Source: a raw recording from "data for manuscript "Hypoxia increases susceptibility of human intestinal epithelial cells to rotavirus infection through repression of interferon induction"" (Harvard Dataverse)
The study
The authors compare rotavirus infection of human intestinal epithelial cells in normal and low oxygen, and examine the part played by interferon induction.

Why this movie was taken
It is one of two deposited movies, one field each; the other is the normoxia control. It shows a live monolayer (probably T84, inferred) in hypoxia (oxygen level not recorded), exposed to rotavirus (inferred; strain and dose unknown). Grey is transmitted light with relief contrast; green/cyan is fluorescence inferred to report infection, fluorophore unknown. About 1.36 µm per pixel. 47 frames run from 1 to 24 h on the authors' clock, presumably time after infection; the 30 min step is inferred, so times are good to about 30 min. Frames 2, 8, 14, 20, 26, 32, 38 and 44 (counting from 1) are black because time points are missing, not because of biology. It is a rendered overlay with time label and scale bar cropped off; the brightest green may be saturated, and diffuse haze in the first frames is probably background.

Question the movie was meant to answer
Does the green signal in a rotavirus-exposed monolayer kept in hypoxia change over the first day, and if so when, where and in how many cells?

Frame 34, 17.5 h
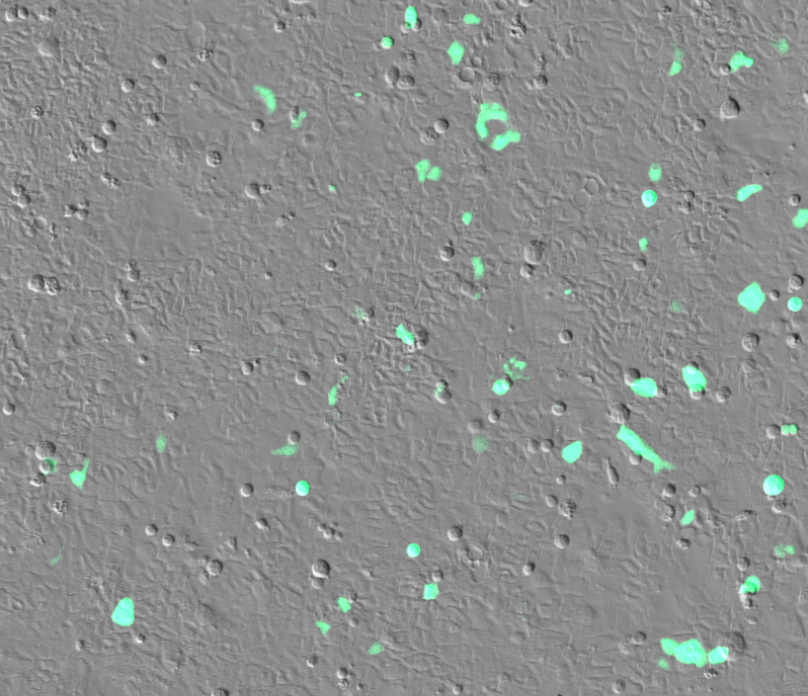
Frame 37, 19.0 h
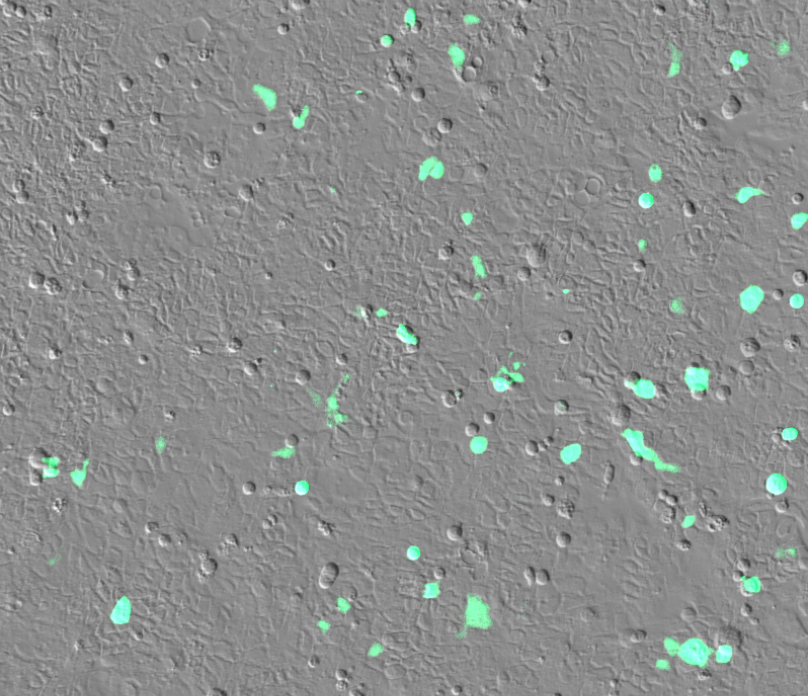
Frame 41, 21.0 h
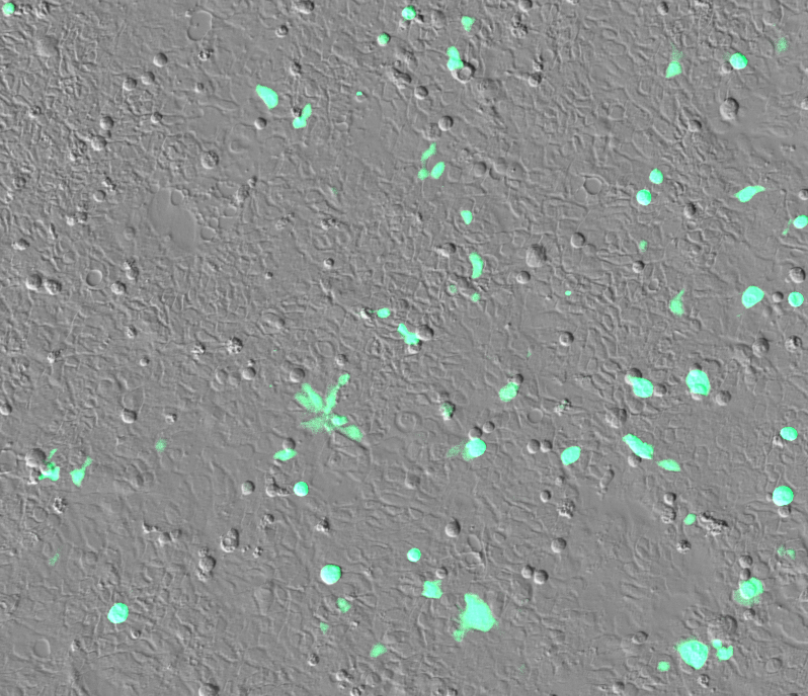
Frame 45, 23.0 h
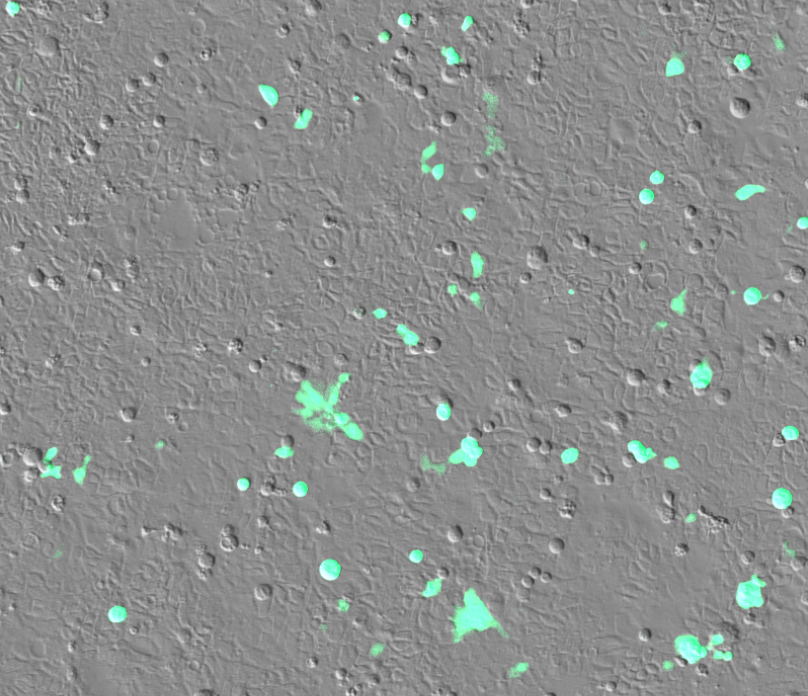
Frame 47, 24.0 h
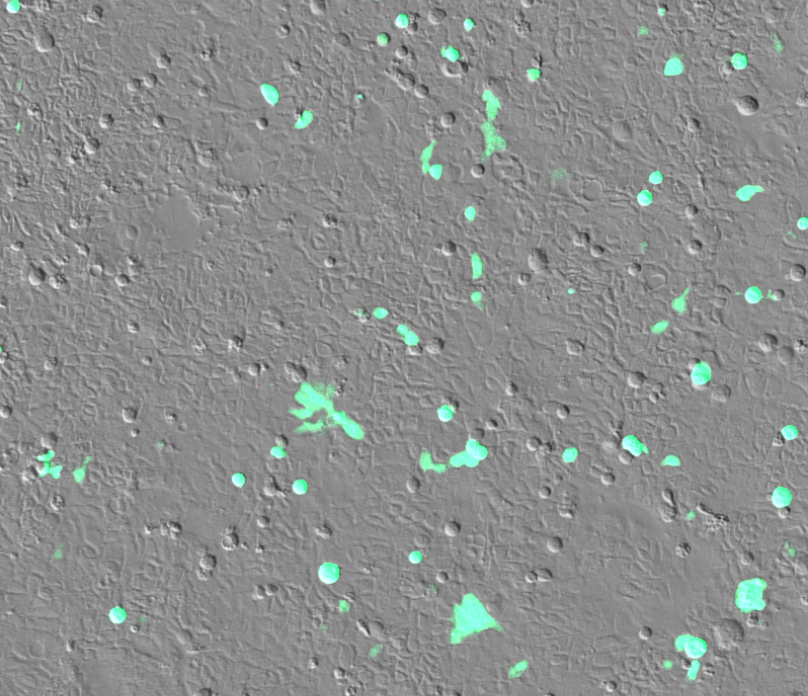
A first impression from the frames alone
Apparent local spread is faster than the first detection delay. Seen: the first positive cells need about 5 h on the movie clock. Rosette signal begins about 1 h after the central cell is lost. Below centre the sequence is a faint cell at 17 h, a neighbour near 21 h and a further patch at 23 h, so the second gap is only about 2 h. Inference: if the clock starts at infection, lysis followed by a new full cycle cannot easily fit the shortest gaps. The neighbours may have been infected before the source died or before it was bright, received a much higher local dose, shared reporter by fusion, or been co-infected at the start.

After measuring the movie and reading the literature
Neighbours light up soon after infected cell vanishes
Around one vanished infected cell in a rotavirus-exposed, low-oxygen cell layer, neighbours began to glow 1-4 hours later, sooner than the 5-6 hours the first cells needed; a fast second round like this is already published for rotavirus.

What cannot be decided first: the file shows light, not virus. Whether cells lysed, when neighbours were infected and by what dose need raw intensities, two-colour virus or timed neutralisation. The field-wide tests available here went against general fast spread.

The finding joins two unlike cases. The first new object appears at 5.0 h and the first flat cells at about 6 h, but isolated onsets have a median of 13 h (n=46). Five hours is only the shortest delay.

The rosette is real, as one case. A large domed cell turns green at 10-11 h and vanishes between 16 and 17 h. Radially arranged cells, visible but not green before, begin to glow from 17.5 to 20 h and brighten for hours. Four hours after the last bright frame there are 1,406 new green pixels; none of 500 random sites and none of 26 bright cells that persisted reach this. The site was picked for being striking. From the loss the lag is about 1-4 h; from the source's own first green it is 6.5-9 h, enough for a cycle, and a side arm was green at 11 h. The lag is thus short only if the clock starts at the loss.

Other losses are mixed. A second hypoxia site shows nothing at 4 h but 1,122 pixels at 6 h. Four later ones could be followed only to 2.5 h, and show nothing unusual. Thus 1 of 2 testable hypoxia sites gained neighbours within 4 h. In normoxia 3 of 4 did, as small spots, so this is not peculiar to hypoxia.

The cluster below centre keeps its first cell bright to 24 h. Its gaps of 3.5-4 h and 1-2 h are confirmed but follow no loss, and staggered primary infection fits equally. Across the field, 19 of 65 onsets are near green cells against 16.7 expected (p=0.29), and near pairs are no closer in time than shuffled ones (6.25 against 5.27 h, p=0.80). The scan statistic is not significant, late cells do not brighten faster, and implanted spread was detected in only 60% of runs. Saturated rendering and black frames blur onsets but would hardly place new green around one hole.

The source paper was not found. PMC11854656, opened, already reports first signal at about 8 h, death, then neighbours 2-4 h later, and attributes the faster second round to high local dose; PMC10790754 offers calcium-wave priming. I conclude that the rosette is probably one example of this known second round; no new phenomenon is left.

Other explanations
1. Neighbours infected before the loss: FOR, side arm green at 11 h and 6.5-9 h from source green; AGAINST, PMC11854656 finds no infectious release before death in MA104. About 30%, overlaps the main explanation.
2. Chance or staggered primary infection: FOR, field-wide nulls; AGAINST for the rosette, loss-site test. About 10% rosette, 60% lower cluster.
3. Reporter transfer by fusion, debris or engulfment: FOR, petals converge on the remnant; AGAINST, signal is near zero right after loss and then rises for hours. About 7%.
4. Refocus or cells closing the hole: FOR, radial folds precede the loss; AGAINST, the cells were visible and not green before. About 5%.
5. Calcium-wave priming (PMC10790754): untestable here; PMC11854656 argues against it for the second-round kinetics. About 10% as a contributor.
6. Rendering: one overlay with thresholded, saturating display, black frames and single-plane view. It shifts onset times by up to about 1 h and hides dim early signal, so lags are upper limits on display delay, not infection times; it is unlikely to create new green only around the lost cell. Under 5%.

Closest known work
Nearest: PMC11854656 (opened), Rotavirus Spreads in a Spatially Controlled Manner. Same: 30 min live imaging, UnaG reporter virus, first signal about 8 hpi, death about 4-6 h later, surrounding cells positive 2-4 h after death, second round stated to be faster (Figure 1A-E), attributed to high local dose with trypsin tests. Differs: MA104 cells, 21% oxygen; it says the model was also confirmed in human intestinal cells. Left as new: only one example in low oxygen, which is not an advance.
PMC9472630 (passages): T84 cells and SA11-UnaG, spread followed 36 h; its Figure 3 is cited by PMC11854656 for infected clusters; no lag claim seen in the passages.
PMC10790754 (passages): calcium waves prime neighbours for faster rotavirus spread in MA104.

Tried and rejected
Field-wide clustering, time-shuffled pairs and scan statistic: no excess in hypoxia. Normoxia onsets cluster against a uniform null (p=0.003) but not local nulls (p=0.11-0.18), so this is field unevenness. Faster rise in late cells: none. Drift and repeated frames: excluded. A first run of the loss-site test returned nothing and was rewritten. Automatic events include debris, movement and growth, so counts are approximate; touching slow growth was dropped, which loses some true neighbours.

